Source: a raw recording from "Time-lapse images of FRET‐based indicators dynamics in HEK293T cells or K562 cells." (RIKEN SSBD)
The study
Clustered protocadherins are cell-surface adhesion proteins involved in neuronal self-recognition. The authors test FRET indicators of protocadherin binding between cells, comparing original with optimized linkers and matched with mismatched pairs.

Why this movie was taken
It is one of several recordings of a matched pair with optimized linkers. Two separately transfected populations of live human HEK293T cells were mixed and imaged 24 h later. Both express a mouse γB2 chimera (EC2-EC3 from γA3) lacking the intracellular domain; one carries the donor mTurquoise2 in EC1, the other the acceptor Venus in EC5. Top, cyan: donor (405 nm excitation). Bottom, yellow: acceptor excited directly at 515 nm, not a FRET channel. Both panels show the same 27.6 x 7.2 µm field around one cell-cell contact. Single confocal plane, 60x; 60 frames about 1.04 s apart, 0 to 61.1 s. Between frames 10 (9.3 s) and 11 (10.4 s), a full-power 515 nm pulse was aimed at an undrawn 2.8 µm circle, about 26% from the left and 54% from the top of each panel, to bleach Venus. Lightly smoothed, enlarged 3x (0.046 µm per pixel); fixed contrast per channel, no drift or fading correction. Temperature unknown.

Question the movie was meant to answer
Does donor or acceptor brightness change at the targeted spot or elsewhere along the contact after the pulse, and how does it evolve?

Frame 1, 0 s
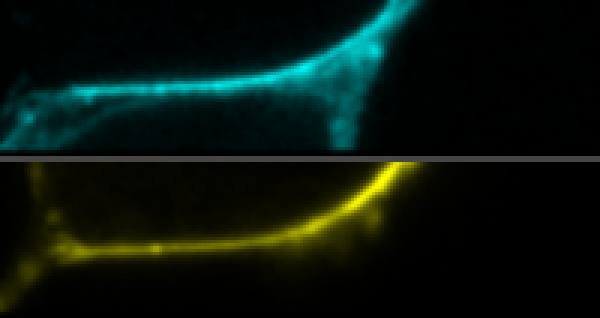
Two HEK293T cells are pressed together, their membranes probably joined by a chimeric γ-protocadherin. In clustered protocadherins generally, EC1-EC4 of molecules on opposing cells pair antiparallel, EC1 against EC4 and EC2 against EC3 (PMC5106212). Here both cells carry the same γA3 EC2-EC3, so they should match, and pairing should bring mTurquoise2 in one cell's EC1 close to Venus in the other's EC5. Bound donor would then lose energy to Venus and be dimmed. Bleaching Venus removes that sink, so donor should brighten locally if FRET is occurring; unbleached molecules moving in would reverse this.

Before the pulse, both proteins line the contact as a thin, continuous band. Donor also marks membranes leading away below the contact, suggesting that the donor cell lies below, while a Venus-labelled edge rises at the left end, suggesting that the acceptor cell lies above. At that end Venus also runs down alongside the donor cell's outer membrane, so the acceptor cell may wrap around it, or a second acceptor cell may meet it there. Venus is about three times denser along the curved right part of the contact than along the straight part, donor only about 1.4 times. A small punctum in the straight part, near the bleach target, holds both proteins; it could be a dense adhesive cluster, a membrane fold or an internalised patch.

Enrichment of both proteins fits trans binding, but two apposed membranes would also overlap at this resolution. Neither panel measures FRET directly.

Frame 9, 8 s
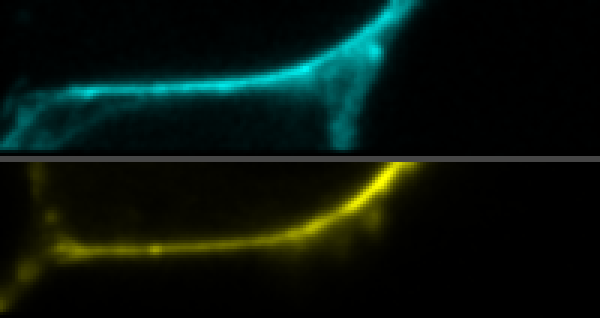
The adhesive contact holds steady before the pulse, while the donor cell's membranes away from it keep remodelling. Both proteins keep the same band and curvature, and Venus remains denser along the curved part. The Venus punctum in the straight part stays within about 0.02 µm over 8 s, and a small donor maximum stays with it, about 10% brighter than the contact on either side. That suits a tethered cluster or fold on the joined membranes better than a freely travelling vesicle, though so short a time cannot exclude a docked one.

Below the contact, donor-labelled folds at both ends shift and a spot at the left fades, probably through actin-driven ruffling or movement out of the focal plane.

A steady band does not mean fixed molecules: balanced exchange would look identical, and only bleaching can reveal it. Averaged over the target, donor varies by only about 2% from frame to frame, so a FRET-related rise must exceed that and coincide with local Venus loss. Venus itself is already fading slowly from imaging, by about 7%.

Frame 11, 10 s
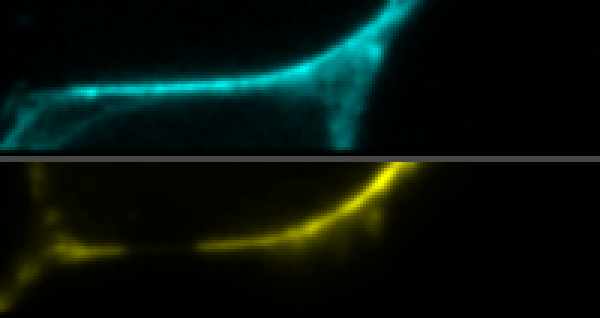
The pulse has destroyed nearly 90% of Venus fluorescence along about 3 µm of the straight part of the contact, leaving proteins that are probably still bound but no longer able to accept energy. Venus is continuous at 9 s and almost absent there at 10 s, and the punctum's Venus has gone dark with its surroundings. The donor band stays unbroken and keeps its shape, so the membranes have not separated.

Within the bleached stretch, mTurquoise2 brightens by about 12% in one frame, several times its earlier frame-to-frame variation. The contact to either side, where most Venus survives, changes by no more than about 2%. A rise confined to the stretch that lost its acceptor is what bound donors would give when their energy sink disappears, so FRET across the contact is now the best explanation. It is not the only one: a cyan-emitting Venus photoproduct is possible, and CFP and Cerulean have been seen to gain 10 to 15% after light at YFP-exciting wavelengths without any acceptor (PMC3072413).

The gap's edges pass from bright to dark over about 1 µm, so little unbleached Venus has entered so far, consistent with molecules slowed by trans binding and lateral clustering. One frame cannot separate this from ordinary slow membrane diffusion.

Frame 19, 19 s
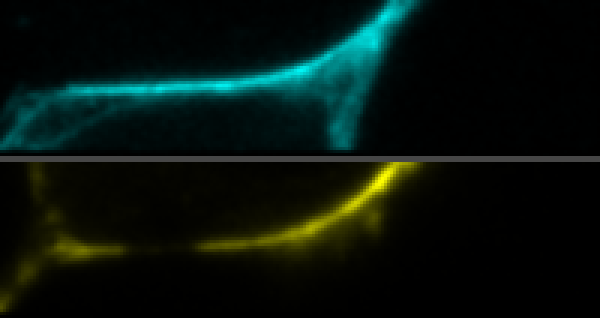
The bleached stretch of the contact is hardly being refilled: nine seconds after the pulse, Venus is still nearly absent over about 3 µm, and the gap's edges are about as sharp as at 10 s. Only about 3% of the original signal returns, all within about 4 s, and then stops; it could be a small mobile fraction or Venus recovering from a reversible dark state. A membrane protein diffusing freely at 0.1 µm²/s would spread more than 1 µm in this time and blur the edges, so tethered molecules become more likely. Because the chimera lacks its intracellular domain, the hold may be extracellular, through trans pairing and cis packing into a lattice. In HEK293T cells, the related γB4 without its intracellular domain does build an ordered array between cells (PMC11830823). Venus on unpaired membrane was not bleached for comparison.

Donor in the stretch keeps its rise of about 10%, while the unbleached contact stays within about 2% of its starting level, as expected if bound mTurquoise2 still faces dark Venus. A bright donor patch left of the gap dims by about 14% at 19 s without a matching change in Venus, so membrane movement or focus can also shift donor locally.

Near the curved contact, the donor cell's membrane folds keep rearranging while the adhesive band holds its shape.

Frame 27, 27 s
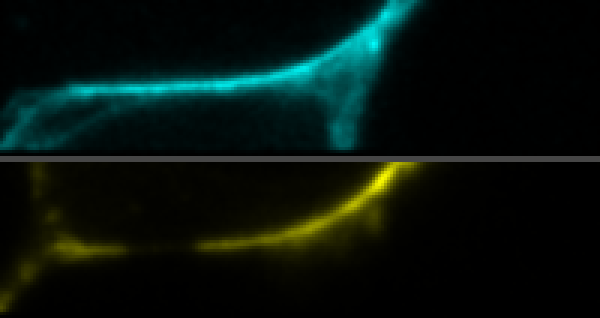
The contact's proteins still do not mix along the membrane: 17 s after the pulse, unbleached Venus has not visibly advanced into the roughly 3 µm gap from either side. By now, free diffusion at 0.1 µm²/s would have carried molecules nearly 2 µm, to about the middle of the gap, so little of the acceptor pool is probably exchanging on this timescale. Slow diffusion without binding remains possible.

Donor across the gap stays about 13% above its level before the pulse while the unbleached contact stays within about 1%, so the rise has not reversed, as expected while no fresh acceptor arrives. The donor patch left of the gap, where Venus survives, brightens again by 27 s but only regains its earlier level, so it is not a second rise.

At the donor cell's outer edge beside the curved contact, a small bright spot shifts and varies in brightness, probably a moving fold or docked vesicle. A faint Venus spur persists near it, perhaps acceptor-cell membrane overlapping the donor cell where the contact tilts.

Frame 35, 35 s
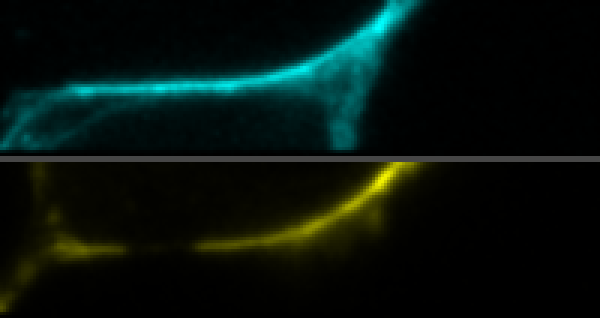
The adhesive contact still holds its proteins in place 25 s after the pulse, while the donor cell's membrane next to it keeps moving. The Venus gap remains about 3 µm wide with both edges where they were at 27 s, and the faint Venus inside does not grow. A mostly immobile acceptor pool remains the best explanation, with very slow diffusion still possible.

mTurquoise2 across the gap stays about 13% above its starting level, while the unbleached straight contact shows no net change, so the donor state set by bleaching shows no sign of reversing.

At the curved contact, a bright donor patch appears on the contact at 28 s while the spot on the cell's outer edge is still there; both are visible at 29 s, and the spot is gone by 30 s. The patch is therefore a separate structure when it first appears, although the spot may merge into the contact afterwards. A second patch joins it farther along the curve at 31 s. By 35 s the first has dispersed, but the second remains, more than 20% brighter than before. Venus beneath them keeps its slow fade with no sudden loss, so donor-cell folds, vesicles or focus explain these brightenings better than lost FRET. A donor rise alone is therefore ambiguous unless acceptor is lost at the same place and moment.

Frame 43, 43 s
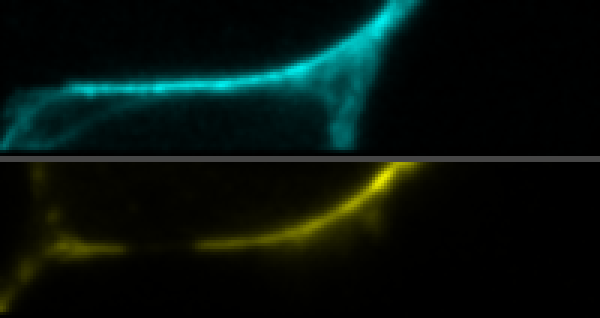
The two cells' adhesive contact remains locked: 33 s after the pulse, the Venus gap is still about 3 µm wide, its edges have not advanced, and the faint signal inside has not grown. If those edges have blurred by less than about 0.5 µm, most of the acceptor pool must diffuse slower than roughly 0.004 µm²/s. That is far below the 0.1 µm²/s taken for a free membrane protein, so trapping is more likely than simple slow diffusion. An adhesive lattice would do this, but crowding or confinement by the cortex could too.

mTurquoise2 across the gap stays about 13% brighter than before the pulse, which keeps lost FRET the best explanation. This tells us little about whether donors also stay put, because a newcomer pairing there would meet the same dark Venus and remain unquenched.

The second donor patch on the curved contact persists to 43 s, still about 20% above its starting level over Venus that fades only slowly. Away from the contact, the donor cell's folds beside the curved part keep changing shape and show a clear loop at 43 s, and a donor spot among the left-hand folds vanishes after 35 s, probably through ruffling or focus changes. The adhesive band does not follow these movements.

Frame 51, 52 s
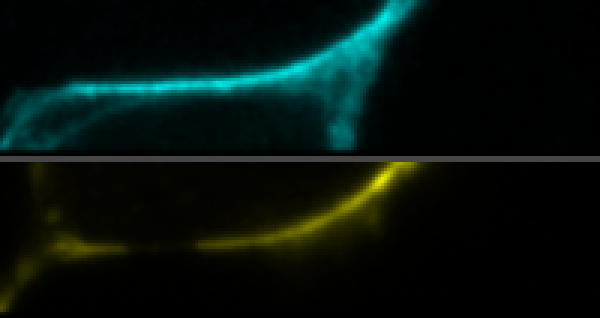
The adhesive contact stays locked. At 42 s after the pulse, the Venus gap is still about 3 µm wide with both edges in place, and the faint Venus inside has not grown. Acceptors are therefore neither sliding in along the contact nor being visibly replaced by exchange or fresh delivery to the membrane. Imaging has by now faded Venus elsewhere on the contact by about 30%, which could hide recovery. Relative to that fading contact, though, the gap still holds at only about 13% of its original level, so a large mobile pool is not refilling it. mTurquoise2 across the gap remains about 13% above its starting level, so the rise attributed to lost FRET persists.

The donor patch on the curved contact fades to about 10% above its starting level, with no matching jump in Venus, as a dispersing fold or vesicle would. The donor cell's folds beside it keep changing shape from frame to frame, probably through modest ruffling or focus shifts, without moving the adhesive band.

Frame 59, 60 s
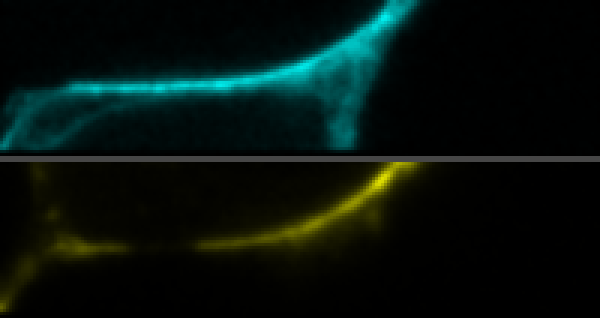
The adhesive contact nears the end of the recording as it was just after the pulse, with its acceptor pool still not mixing 50 s later. The Venus gap remains about 3 µm wide with edges at the same places, and the faint Venus inside has not grown. The edges have broadened by less than 0.1 µm since 10 s, so most acceptors diffuse slower than about 0.001 µm²/s. This fits molecules held in an adhesive lattice, although exchange over minutes would be missed.

mTurquoise2 across the gap is still about 12% above its starting level, a lasting rise that supports FRET. The unbleached contact toward the curve has gained only about 2 to 3% while its Venus faded by about a third; slow loss of acceptor would push donor in that direction, but so small a change could be focus. A donor patch just beyond the gap's curved-side edge, where Venus survives, keeps its position while its brightness flickers. This hints that donors are held too, though a stable membrane fold would look the same.

The donor cell's folds beside the curved contact shift slightly, without moving the adhesive band.

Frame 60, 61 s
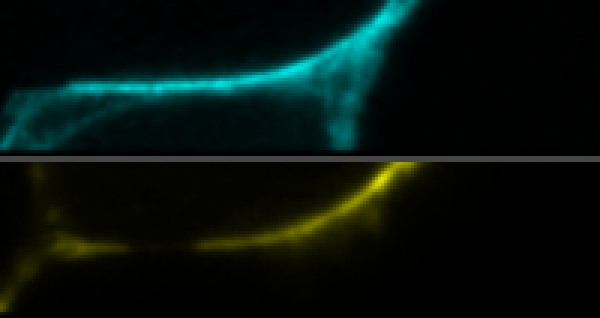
The adhesive contact does not visibly change in this last second: the Venus gap keeps its width and edges, and mTurquoise2 still runs unbroken across it. Small brightness changes in the donor cell's folds beside the curved contact are no larger than earlier frame-to-frame flicker, so they are not evidence of a new process.

Over the whole movie, the pulse removed Venus locally within one frame, and almost no acceptor returned in about 51 s. Most acceptors at this contact are therefore held in some way, possibly by trans pairing and lateral packing. Since the chimera has no intracellular domain, such holding would not need its own cytoplasmic tail, although links through partner proteins remain possible.

The donor rise at the target, 10 to 13%, has lasted without reversal and did not appear on the neighbouring contact, as expected if bound donors still face dark Venus. Other matched recordings of this dataset show the same abrupt rise, while two mismatched contacts show little or none after similar Venus loss. FRET between paired molecules is therefore well supported here.

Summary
Two HEK293T cells adhere through a chimeric γ-protocadherin, with the mTurquoise2 cell probably below the contact and the Venus cell above it. Matched γA3 EC2-EC3 should let opposing molecules pair antiparallel, bringing donor near acceptor. From 0 to 9 s both proteins line a steady band, while the donor cell's folds beside it keep remodelling. The pulse removes nearly 90% of Venus along about 3 µm of the straight part by 10 s, and the unbroken donor band shows that the cells stay joined. mTurquoise2 there brightens by about 12% in one frame and stays 10 to 13% up, as expected if paired donors have lost their energy sink. From 10 to 61 s the Venus gap keeps its width and edges, so most acceptors at the contact barely move. Trans pairing and lateral packing may hold them, and the missing intracellular domain means their own cytoplasmic tail is not needed. Donor-cell folds keep shifting to the end without moving the contact.

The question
Yes, both change at the targeted spot. Venus there falls to about a tenth between 9 and 10 s. About 3% of the original signal returns within 4 s, then nothing more by 61 s once fading is allowed for. Elsewhere Venus persists but fades steadily, by about a third over the movie. Donor at the target steps up by about 12% between the same two frames, against about 2% normal variation, and shows no reversal. The contact beside it changes by no more than about 2% at the pulse, and the unbleached contact toward the curve gains only 2 to 3% by the end. Larger donor changes elsewhere, notably patches on the curved contact from 28 s that reach about 25% and partly persist, come without sudden Venus loss and are probably folds, vesicles or focus.

Three other matched recordings show donor steps of about 9, 11 and 24%. Two mismatched contacts show about 0 to 6% after similar Venus loss, within their own variation. This supports trans FRET and argues against a Venus photoproduct or direct photoactivation of the donor, which can mimic a 10 to 15% gain in CFP and Cerulean (PMC3072413). Few recordings were compared, so an acceptor-free control would still help.

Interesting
1. Contact acceptors hardly exchange for 51 s without an intracellular domain; the edges imply diffusion below about 0.001 µm²/s for most. An adhesive lattice is plausible, since tail-less γB4 forms an ordered array between HEK293T cells (PMC11830823). But the two mismatched contacts, which should lack trans pairing, also refilled poorly, and in E-cadherin the tail, not cis or trans binding, slowed diffusion (PMC4728362). I am confident about the missing recovery and unsure of the cause. Bleach Venus on free membrane and in trans and cis mutants, and follow recovery for many minutes.

2. Venus is about three times denser along the curved contact than the straight part, donor only about 1.4 times. Acceptors may exceed donor partners there, perhaps through cis packing, or the membrane may be tilted or folded. The difference is clear, its meaning uncertain. Z-stacks with a membrane dye and local FRET efficiency would separate these.

3. The donor cell's folds remodel while the contact stays still, and a faint Venus spur persists among the folds beside the curved part. The lattice may resist cortical movement; the spur could be overlapping membrane or acceptor protein pulled into the donor cell. Fold movement is fairly sure, both interpretations speculative. Actin inhibition would test the first, 3D imaging with an endocytosis block the second.

